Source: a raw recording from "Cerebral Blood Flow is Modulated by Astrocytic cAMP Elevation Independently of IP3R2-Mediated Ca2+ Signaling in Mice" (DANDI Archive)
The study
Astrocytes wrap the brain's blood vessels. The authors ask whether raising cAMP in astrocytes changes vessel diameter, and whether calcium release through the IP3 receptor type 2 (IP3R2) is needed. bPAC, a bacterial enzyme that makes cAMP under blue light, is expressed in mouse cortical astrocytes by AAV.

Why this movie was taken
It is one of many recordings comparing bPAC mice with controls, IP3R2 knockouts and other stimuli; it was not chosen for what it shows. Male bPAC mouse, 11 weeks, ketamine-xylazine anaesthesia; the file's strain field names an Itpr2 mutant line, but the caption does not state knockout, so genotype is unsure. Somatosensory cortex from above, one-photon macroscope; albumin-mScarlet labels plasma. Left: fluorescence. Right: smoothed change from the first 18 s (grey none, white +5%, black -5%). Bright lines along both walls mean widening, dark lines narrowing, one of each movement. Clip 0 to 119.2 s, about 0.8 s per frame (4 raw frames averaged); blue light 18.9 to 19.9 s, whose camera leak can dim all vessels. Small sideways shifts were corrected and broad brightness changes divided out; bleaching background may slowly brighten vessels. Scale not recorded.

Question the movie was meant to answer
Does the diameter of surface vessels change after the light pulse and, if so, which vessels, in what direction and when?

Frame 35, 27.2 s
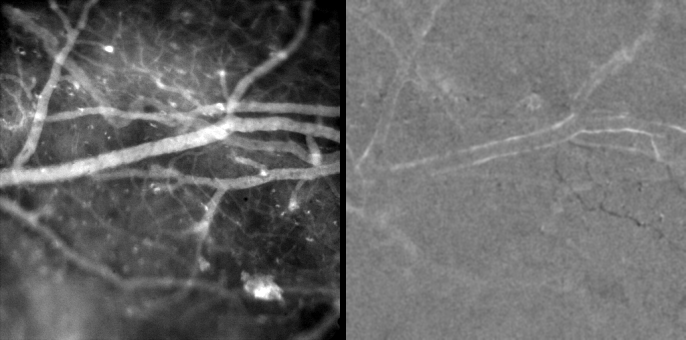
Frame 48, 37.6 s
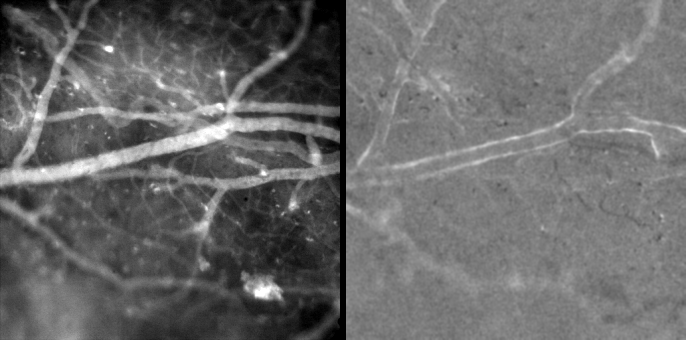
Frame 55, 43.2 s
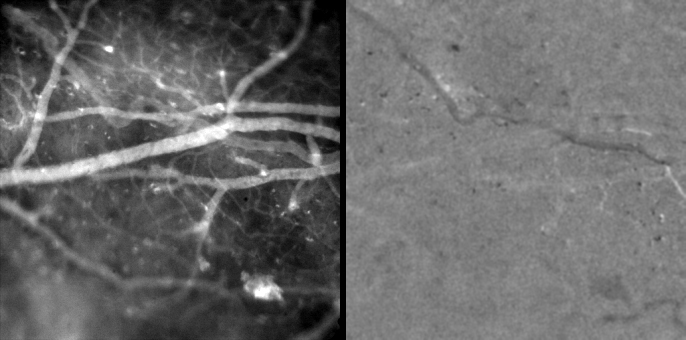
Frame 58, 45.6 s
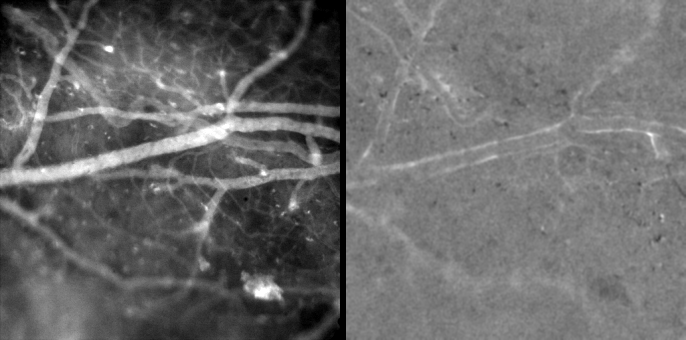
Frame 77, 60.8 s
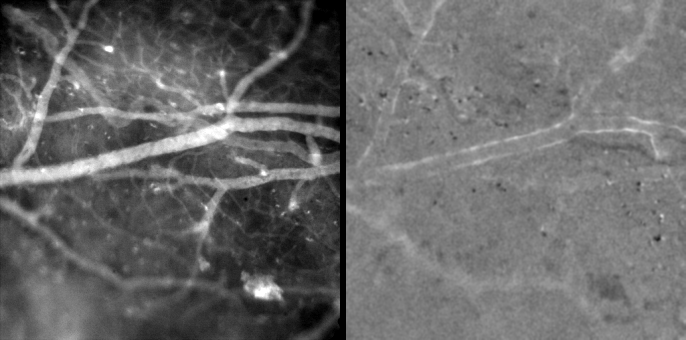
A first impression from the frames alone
Venous calibre change is selective: neighbouring vessels do not join a swing that should be shared if it were pressure. Frames: paired edges widen the trunk, continuation, junction tributary and upper-left vein from about 25.6 to 62 s, then narrow them to the end, most strongly at 104.8 s. The two bright vessels beside the continuation never develop comparable paired lines. The lower vein widens but does not clearly narrow. Established: a rise or fall in venous pressure should distend or deflate all connected thin-walled veins. Inference: the pressure explanation used in the notes does not by itself predict this selectivity. The unresponsive vessels may be dural, stiffer or arterial, or the responsive veins may receive a local inflow or wall-tone change. Vessels that lie within reach of cortical astrocytes would be the ones expected to follow an astrocytic signal.

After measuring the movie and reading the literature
One vessel set swings, its neighbours stay still
In a mouse brain seen through the skull, one set of vessels widened by about 2% and later narrowed while equally sharp vessels beside it barely changed; the same set was already the restless one before the light, so it is probably a vessel type (perhaps arteries) and not a target chosen by the light.

What could not be tested comes first: vessel type, depth, flow, and dependence on light in this mouse.

The selectivity is real. Of ten vessels measured, five (trunk, continuation, junction tributary, upper-left vessel, short connector) widen by 2.1-2.6% between 26 and 62 s and lie 1.4-2.8% below baseline after 70 s. They move together, r 0.96-0.99. Three stay within 1% on average, including both vessels the reader named. These are as sharp as the responders, and an injected 2% widening is recovered in them, so the reader's first refutation, blur, fails. Two vessels are intermediate: the lower blurry vessel follows the trunk at half gain, and a side branch drifts slowly. The lower parallel vessel also drifts down (r 0.82 with the trunk, but only 0.32 once slow trends are removed). The split is strong but not absolute. Averaging and brightness division cannot make paired wall lines in one sharp vessel and spare its neighbour, though they hide fast events.

The same pattern appears in four of four other bPAC movies, three mice in all. The direction does not repeat: in another field of this mouse the set widens then narrows in one recording and narrows in the next.

The most telling result is what happens before the light. In five of five bPAC movies the vessels that fluctuate most in the first 18 s are those that swing most later (rank correlation 0.70-0.92, p below 0.02 in four). The subset is therefore set by the vessels themselves and not picked out by the pulse. In the main movie the trunk had already risen at about 12 s. This weakens the suggestion that the subset marks vessels within reach of stimulated astrocytes. Two other mice do show selective widening of 3.8-5.9% after light, which may be the paper's effect or a direct effect of blue light, known in naive mice (abstract). The one control had no comparable vessel.

The reader is right that shared pressure in equally compliant veins would not give this, but nothing shows that the vessels are veins. Restless arteries beside quiet veins is the simplest account: meningeal arterioles can react where venules do not, and a closely similar preparation identifies arterioles by spontaneous diameter changes and leaves dural vessels visible. The layout, a moving vessel between two still ones, fits. Yet passive veins of differing stiffness are not excluded, and my test for independent wall contraction was inconclusive. I put the arterial reading at 55%.

Selective vessel behaviour beneath thinned skull is known; this is another instance. The source paper could not be opened.

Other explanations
1. Responders are veins distended by pressure; flat vessels are stiffer or in another compartment (25%). For: zero-lag synchrony. Against: a large sharp neighbouring trunk is flat in the other field. Not excluded.
2. Superficial vessels squeezed as deeper vessels fill (10%). For: deeper blurred vessel brightens as responders narrow in 2 of 3 segments of 169 (r -0.76, p 0.002; -0.60, p 0.014) and in 1-2 of 4 deep segments in 172 (r -0.70, p 0.026; -0.67, p 0.10). Against: third segment of 169 r -0.24, p 0.14; 0 of 4 in 173; high-pass r near zero. Brightness is not diameter.
3. Astrocyte cAMP acting on vessels in reach (15% as main cause in this mouse; can overlap with the class account). For: 154 (2 vessels, +3.9 and +4.3%) and 186 (4 vessels, +3.8 to +5.9%) widen after light, other vessels there at most +2.0% at 26-62 s. Main-movie slope rises from -0.9 to +2.7% per 10 s. Against: similar selective movement before light; the main trunk also rose at about 12 s; 172 was rising at 4% per 10 s before light and paused after; 173 was already falling at about 1% per 10 s. Late exceptions: 'top' in 154 +2.3%, 'lowbr' in 186 +3.2%.
4. Direct blue-light effect on vessel muscle: not excluded; one control is too few.
5. Blur, defocus, bleaching, movement: below 3%.

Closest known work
Nearest: PMC3938546 (opened in passages). Thinned skull or window, anaesthetised rats: meningeal arterioles constrict to a nitrate donor, cortical arterioles dilate, venules change insignificantly. Same: one vessel class moves beside another that does not. Differs: drug, rat, types known from flow.
PMC4181491 (opened): awake mice, locomotion; most dural vessels constrict (29), 8 do not respond, 3 dilate, all pial vessels dilate. Same: responders and non-responders together. Differs: awake, two-photon depth.
PMC10487464 (opened in passages): albumin-mScarlet, skull thinned until dural vessels show; arterioles recognised by morphology and spontaneous diameter changes; small response to light in wild type too. Same: preparation and spontaneous changes. Differs: Gq stimulus, awake.
PMC11931294 (opened in passages): locomotion lowers blood content of large draining veins, with narrowing shown in one example; cites dural constriction as making space (rival 2).
PMC5290324 (not opened; abstract): light alone dilates arterioles in naive mice (rival 4).
Left as new: only the quantified selectivity in these recordings, and that it precedes the light.

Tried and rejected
Blur or defocus as cause of the flat traces: rejected. Exchange of space with deeper vessels: slow trend in 169 and partly 172, absent in 173 and at high pass. Independent contraction along vessels: looked supportive in a check, but the noise model added in a check fails on flat vessels too, so it is dropped as evidence. Light-locking within this mouse: not found. Unstable fits on some deep vessels (blurH in 172/173, artUL in 169) and ULblur in 154 were not used for width.

